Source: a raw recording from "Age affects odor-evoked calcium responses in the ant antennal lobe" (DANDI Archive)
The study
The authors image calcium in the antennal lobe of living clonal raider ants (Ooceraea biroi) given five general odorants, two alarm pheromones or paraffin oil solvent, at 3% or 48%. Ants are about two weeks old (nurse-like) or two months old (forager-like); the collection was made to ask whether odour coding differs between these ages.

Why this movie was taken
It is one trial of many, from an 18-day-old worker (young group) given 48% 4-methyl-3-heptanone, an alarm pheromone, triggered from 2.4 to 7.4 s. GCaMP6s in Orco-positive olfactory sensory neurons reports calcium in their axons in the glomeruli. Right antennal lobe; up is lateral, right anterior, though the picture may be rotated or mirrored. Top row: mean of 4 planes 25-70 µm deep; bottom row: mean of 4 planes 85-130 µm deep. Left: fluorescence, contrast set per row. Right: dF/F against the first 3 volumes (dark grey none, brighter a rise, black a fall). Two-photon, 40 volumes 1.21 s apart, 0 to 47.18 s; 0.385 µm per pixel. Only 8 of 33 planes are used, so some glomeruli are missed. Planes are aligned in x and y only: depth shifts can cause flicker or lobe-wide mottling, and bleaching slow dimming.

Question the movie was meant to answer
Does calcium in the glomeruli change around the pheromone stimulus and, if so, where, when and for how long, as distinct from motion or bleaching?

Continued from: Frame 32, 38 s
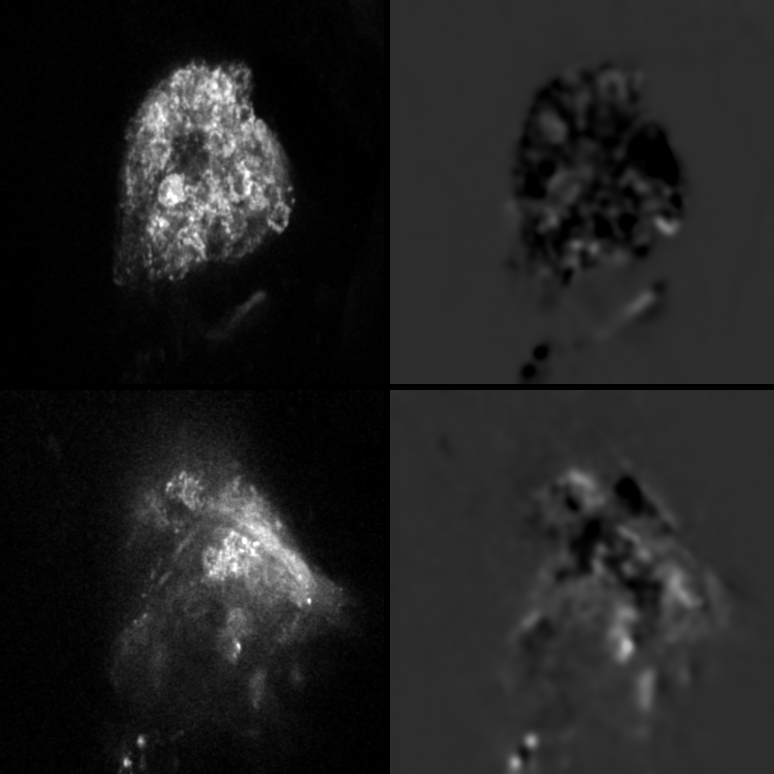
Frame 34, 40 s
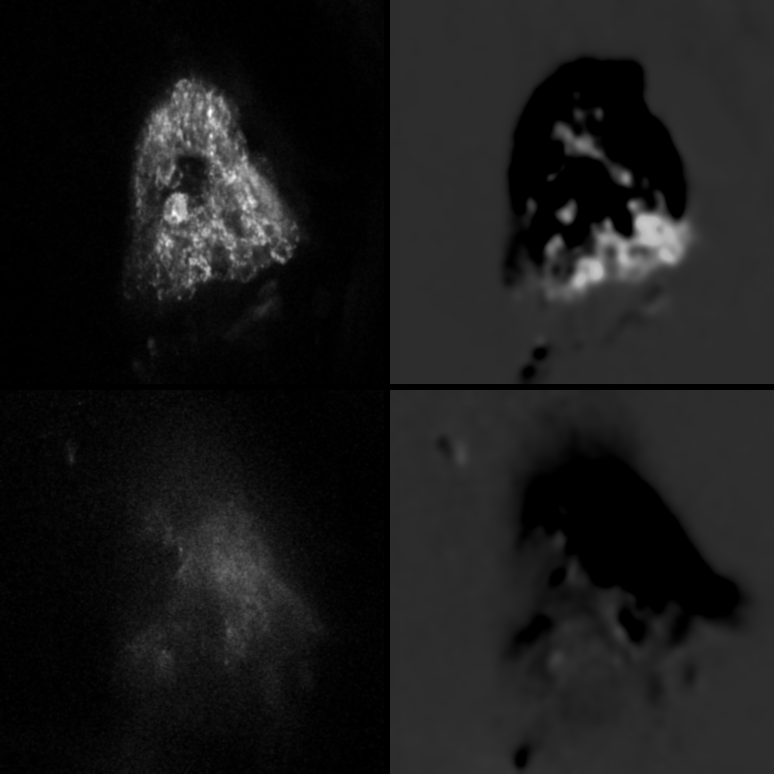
The whole antennal lobe has lurched again, so these huge apparent falls and rises are not sensory-neuron firing or silencing. The lobe is fairly settled at 39 s, although the compact deep glomerulus's tail and the anterior-medial streak fade together. Within about one volume the lobe then jumps medially: in the shallower planes the brightest glomerulus and the unlabelled gap travel with its edges. The rise along the medial-anterior margin and the fall around the lateral margin repeat the 29 s pattern.

Depth changes too. The deeper axon band, punctate cluster and deep lateral glomerulus dissolve into haze, while the shallower outline narrows and gains a straight, streaked anterior-lateral side like the deeper lobe. The tissue has probably risen, leaving the deep planes mostly beneath the labelled axons. Muscle contraction or haemolymph pressure could do this.

The compact deep glomerulus is no longer recognisable, so its calcium cannot be judged about 33 s after the trigger ended.

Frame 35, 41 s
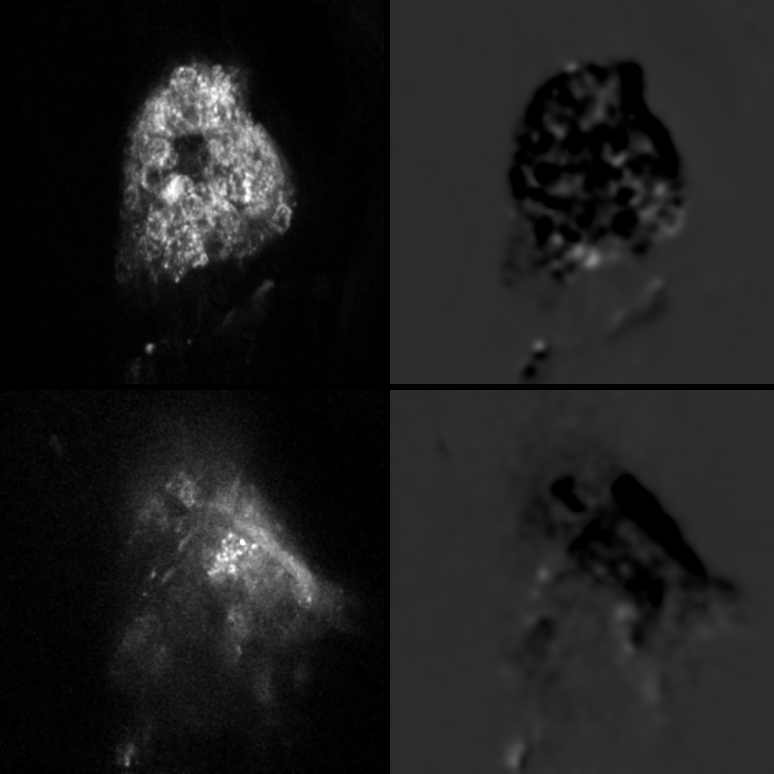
The antennal lobe is recoiling laterally after its 40 s jump, much as it did at 30 s, so the tissue is probably springing back elastically once the force on it eases. In the shallower planes the brightest glomerulus and the unlabelled gap travel back together, the outline rounds out, and rimmed glomeruli replace the streaked texture. The medial-anterior rise collapses within about one volume as those axons leave, which is too coordinated for calcium clearance.

In the deeper planes, the axon band, punctate endings and deep lateral glomerulus re-emerge from the haze, along with a bright spot outside the lobe, which supports a return in depth. The return is incomplete: a steep fall still follows the band's outer side, and the shallow mosaic of falls suggests that terminals remain offset.

Near the compact deep glomerulus there is only a weak rise beside a fall. That pairing suggests displacement, so its calcium still cannot be judged about 34 s after the trigger ended.

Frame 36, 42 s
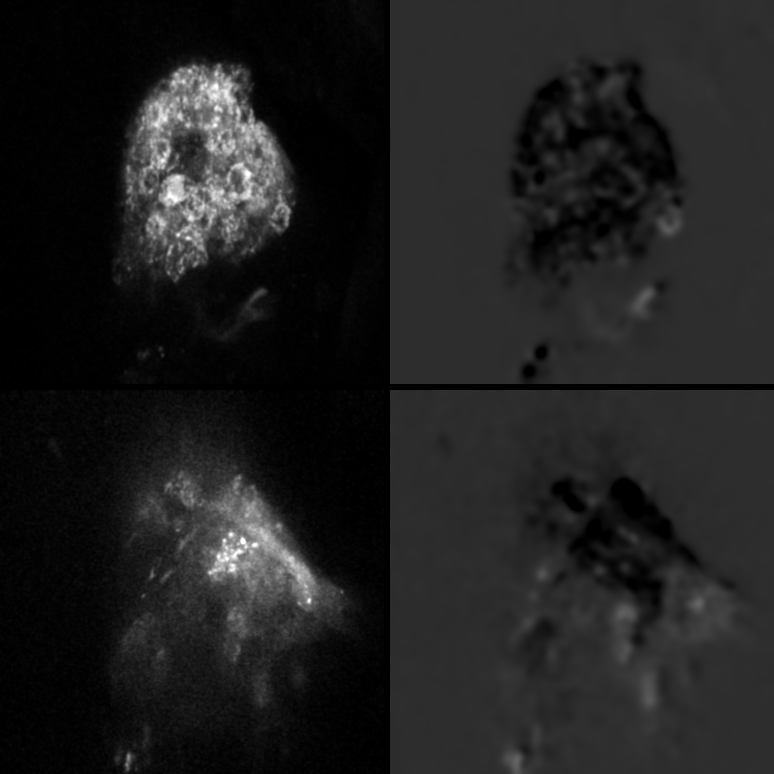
The antennal lobe is settling further toward its earlier depth, retracing its recovery at 30 to 31 s, which supports an elastic return rather than renewed sensory-neuron firing. In the shallower planes, the deep falls ease across the lobe within about one volume, the rise at the medial edge vanishes, and the brightest glomerulus and a rimmed one anterior to it become crisp again. The strand outside the lobe sharpens in step. A small glomerulus at the anterior margin keeps a rise, but it follows the rim, so its axon terminals are probably offset rather than newly active.

Deeper, the fall along the axon band's outer side shrinks toward its lateral end, while a diffuse rise appears around its anterior end, suggesting that the tissue is still slightly misplaced. The compact glomerulus regains a modest rise with its medial tail, about 35 s after the trigger ended. The anterior-medial streak returns with it, again favouring position over calcium, although residual calcium cannot be excluded.

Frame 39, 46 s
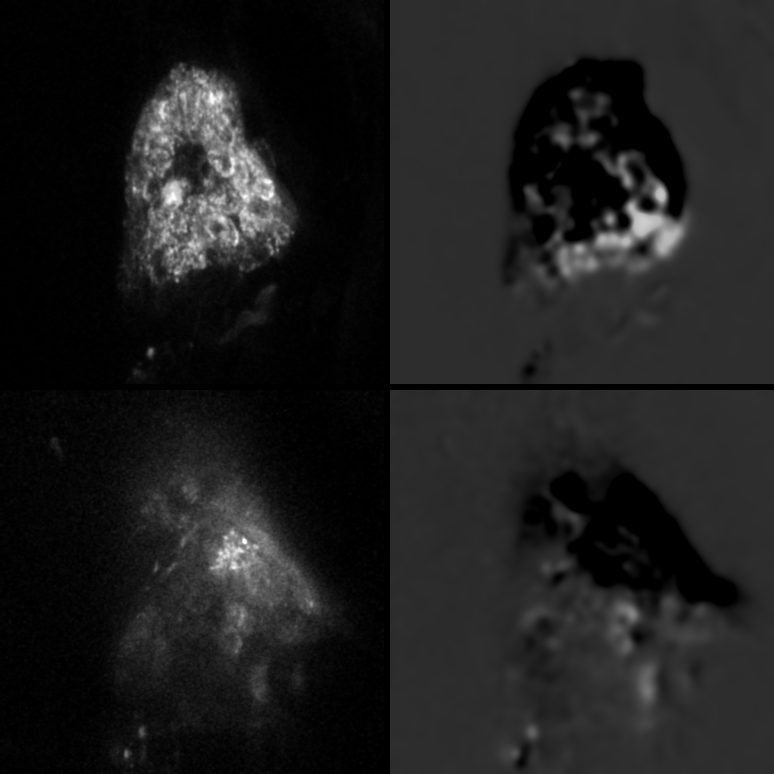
The antennal lobe holds fairly steady from 42 to 45 s, then lurches for a third time, so the dramatic pattern at 46 s is again mostly displaced tissue rather than sensory-neuron firing. In the shallower planes, the lobe narrows laterally, its anterior-lateral side straightens and rimmed glomeruli give way to other outlines, as at 29 and 40 s. The rise along the medial-anterior margin and the fall around the lateral edge form within one volume, while the strand outside the lobe changes shape.

The shift is probably smaller than at 40 s: the brightest glomerulus and unlabelled gap move only slightly medially, and deeper, the punctate cluster stays visible although the axon band fades. Repetition at uneven intervals suggests intermittent muscle contraction or body movement.

The compact deep glomerulus and its tail now appear as two bodies with a dark flank, beside a persistent anterior-medial streak. Residual calcium about 39 s after the trigger ended cannot be separated from changed position.

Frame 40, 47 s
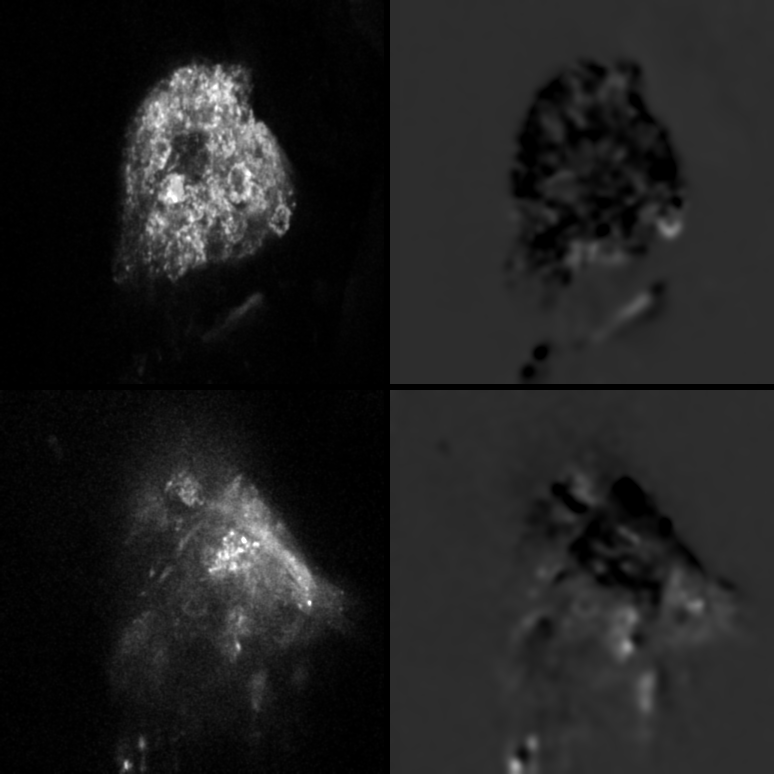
The antennal lobe recoils for a third time, again within about one volume, so brief force and elastic return explain this interval better than a burst and collapse of sensory-neuron firing. In the shallower planes, the lobe rounds out, rimmed glomeruli return, and the medial-anterior rise shrinks to a curved rim around one small anterior glomerulus as the strand outside the lobe sharpens. Deeper, the axon band and lateral glomerulus re-emerge, but remaining falls show that the return is incomplete.

The compact deep glomerulus again becomes a dim body with a bright medial punctum, as at 28 and 38 s, so similar terminals are probably being sampled. Its rise, and that of the anterior-medial streak, remain about 40 s after the trigger ended, which suits a lasting depth offset better than calcium. The smaller posterior glomerulus and the shallow posterior-lateral patch are back near rest.

Overall, the pheromone evoked a sparse response from about 5 s: calcium rose in the compact glomerulus, the smaller posterior one and the shallow patch, and in the latter two declined over some 30 s. Focal falls in the anterior-lateral shoulder and posterior oval may be suppressed firing. Nothing shows lobe-wide activation or inhibition.

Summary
Orco-positive sensory neurons carry odour signals from the antenna into the antennal lobe. When odorant opens their receptor-Orco channels they spike, and calcium entering their axon terminals brightens GCaMP6s. As known from other insects, terminals sharing a receptor converge on common glomeruli, so an odour becomes a pattern of active glomeruli. The lobe begins at rest, its dF/F near zero. From about 5 s, during the pheromone trigger, calcium rises in a compact deep glomerulus medial to the punctate cluster, a smaller one more medial and posterior, and a shallow posterior-lateral patch. All peak at about 10 to 11 s, after the trigger ends. The smaller glomerulus and the patch then decline slowly, while the compact one drops at 15 s and from about 21 s rises and falls with non-glomerular tissue. Meanwhile an anterior-lateral shoulder and a posterior oval darken by about 30%. The whole lobe jumps about 7 µm medially at 29 and 40 s, and about 1.5 µm at 46 s, recoiling within about one volume each time. At 47 s the axon band and most glomerular outlines have returned, with terminals still offset from baseline.

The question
Yes, in a few glomeruli. Calcium rises from about 5 s in the compact glomerulus (about double by 11 s), the smaller posterior one (about 80%) and the shallow patch (about a third). Their onset precedes any change in the deep spots outside the lobe, and a second trial of this pheromone in the same ant repeats the same sites. The smaller glomerulus is at about half its peak by 18 to 19 s and near rest by 38 s; the patch is at about half by 24 s and near rest by the late thirties. The compact glomerulus is still raised at 19 s, but its later course is mixed with depth change. The patch also responds to 3-hexanone in this ant, so it is not specific to the pheromone. The shoulder and oval falls begin around the trigger and recur in the second trial, and 3-hexanone does not lower the shoulder around its pulse. They may be suppressed firing, as known in flies (PMC5676773), although repeatable displacement remains possible. The paired margins of rise and fall at 29, 40 and 46 s are motion, and bleaching probably adds to the slow lobe-wide dimming. No lobe-wide activation appears, although 3-hexanone brightens most of the deep planes in the same ant. Unsampled planes could hide other responses.

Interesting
1. The lobe lurches at 29, 40 and 46 s, recoiling each time. Intermittent muscle contraction or haemolymph pressure could pull the brain. An alarm reaction is not needed to explain it: the second pheromone trial in this ant has no such lurch, and its 3-hexanone trial already has one before the odour. I am confident of the movement but not of its cause. Filming the body and antennae, and comparing lurch rates across odours and paraffin oil trials, would test this.

2. Axon terminals form bright rims around dim cores in several shallow glomeruli, whereas a deep cluster has discrete bright puncta. This could reflect different synaptic layouts, with unlabelled dendrites in the cores. I am fairly sure of the difference, but not of its meaning. Co-labelling projection neurons and presynaptic sites at high resolution would test it.

3. One shallow glomerulus stays exceptionally bright from 0 to 47 s, even when displaced. Dense innervation, high reporter expression or tonic firing could explain it. The brightness is clear, but I cannot choose between causes. A calcium-insensitive reporter in the same neurons, and imaging before and after antennal nerve cutting, would separate them.

